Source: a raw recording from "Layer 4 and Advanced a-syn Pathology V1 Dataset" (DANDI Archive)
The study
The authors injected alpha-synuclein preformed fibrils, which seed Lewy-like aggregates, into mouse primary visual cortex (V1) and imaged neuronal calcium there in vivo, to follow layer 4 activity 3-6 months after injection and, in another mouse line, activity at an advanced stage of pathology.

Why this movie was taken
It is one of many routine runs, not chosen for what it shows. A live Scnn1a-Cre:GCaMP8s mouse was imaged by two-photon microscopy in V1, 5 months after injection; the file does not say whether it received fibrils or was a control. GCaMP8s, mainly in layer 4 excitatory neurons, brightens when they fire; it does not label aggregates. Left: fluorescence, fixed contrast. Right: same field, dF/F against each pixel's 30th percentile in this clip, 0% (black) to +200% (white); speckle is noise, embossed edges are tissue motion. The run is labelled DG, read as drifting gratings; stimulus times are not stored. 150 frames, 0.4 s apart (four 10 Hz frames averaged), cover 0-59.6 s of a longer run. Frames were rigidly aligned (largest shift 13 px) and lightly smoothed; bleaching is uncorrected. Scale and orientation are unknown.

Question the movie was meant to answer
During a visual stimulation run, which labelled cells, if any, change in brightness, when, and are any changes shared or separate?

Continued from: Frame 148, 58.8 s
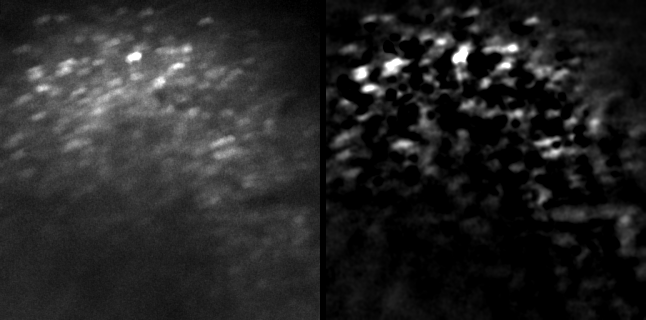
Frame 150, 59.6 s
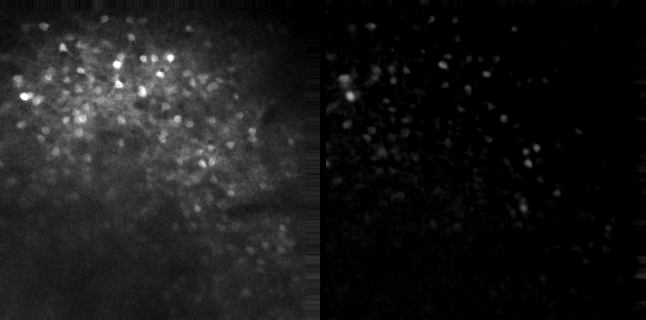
The layer 4 neurons end the clip mostly near baseline, so the last widespread brightening was movement rather than shared firing. By 59.2 s somata are sharp, and their pattern matches the 59.6 s pattern moved sideways as a unit by about 5% of the field: the far-left pair, the upper row and the lower-right group keep their spacing. The bright and dark spots at 59.2 s therefore largely mark the same cells' new and vacated positions, until alignment restores register at 59.6 s. The brain is thus back at its resting depth by 59.2 s but still displaced sideways at the end. This is unlike the earlier rearrangements, including that at 58.4 s, which no sideways shift brings back into match and which remain best explained by depth.

Back in register, the neuropil is low, while a neighbour of the far-left pair and the lower-right group are modestly raised. The brightest far-left soma is still about twice its baseline, and as bright over its surroundings as at 58.0 s. That is long for GCaMP8s after a single burst, so continued spiking is likely, though residual displacement or focus could contribute. Separate activity in a few neurons remains better supported than a common response, and none can be tied to a grating without stimulus times.

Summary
Layer 4 neurons relay visual input through V1; when they fire, calcium enters and GCaMP8s brightens. Activity was sparse and mostly uncoordinated. One neuron and its process were strongly bright at 0 s, rose again at 5.6-6.4 s, fell near baseline by about 11 s, and were raised again from 28 s with a peak near 49 s. Neighbouring somata peaked separately at 16.4 and 19.2 s. One soma stayed bright from 42.4 to about 53 s, while several others overlapped with unequal timing at 47-53 s. Neuropil rose and fell repeatedly across the whole field, often while the plane was steady.

Brain movement dominated 23.6-26.4, 38.0-39.2 and 54.4-59.2 s, probably because the mouse moved. Dark imprints marked resting cells and other somata appeared, and no sideways shift restored the match, so the plane probably changed depth. Smaller jumps at 5.6, 13.2, 20.8, 32.4, 36.0 and 47.2 s also swapped cells in and out of focus; the one at 13.2 s lasted until 20.8 s. At 58.8-59.6 s the tissue slid sideways. By 59.6 s the resting cells were back in register and the neuropil was low, with one far-left soma still about twice its baseline.

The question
Partly answered. Some labelled cells change brightness, and the better-supported changes are separate because the plane was steady: opposite timing in neighbours at 16.4 and 19.2 s, the long response beginning at 42.4 s, and unequal peaks from 47.6 to 50.0 s. Some shared input is possible at 42.4 s, when the sustained soma, a right-edge soma and the neuropil rose in the same 0.4 s. The common onset at 47.2 s coincides with a plane jump. The largest shared changes, at 23.6-25.6, 38.0 and 54.8-58.8 s, coincide with movement and cannot be counted as a common response, but neuropil rose at 22.8 s, before the first displacement. Without stimulus times no change can be tied to a grating, and neither orientation tuning nor an effect of alpha-synuclein can be judged.

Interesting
First, the displaced tissue returns to nearly the same sets of somata: 26.0, 38.0 and 54.8 s resemble one another, as do 24.0 and 55.2 s. The brain may move to similar depths during a repeated behaviour. I am confident of the match, not of the behaviour. Matching frames to a z-stack, with treadmill and face recordings, would test it.

Second, one soma stayed bright for about 10 s (42.4-53 s), with renewed rises. The first rise came in a steady plane, so repeated firing is more likely than focus; the later part spans a plane jump. Confidence in prolonged calcium is moderate to high, in its cause lower. Repeated trials with a calcium-independent red marker would control for focus, and cell-attached recording would separate firing from clearance.

Third, the diffuse signal rises and falls by 15-30% within a second or so in steady tissue, in proportion to local brightness and more than the contrast of individual cells. Uniform stray light does not fit; shared neuropil calcium does, with moderate confidence, although a change in excitation could contribute. In layer 2/3 of other mice, neuropil fluctuations are coherent over at least 200 micrometres [PMC5519560]. Stimulus logs, pupil and running records and a calcium-independent marker would show what drives it.

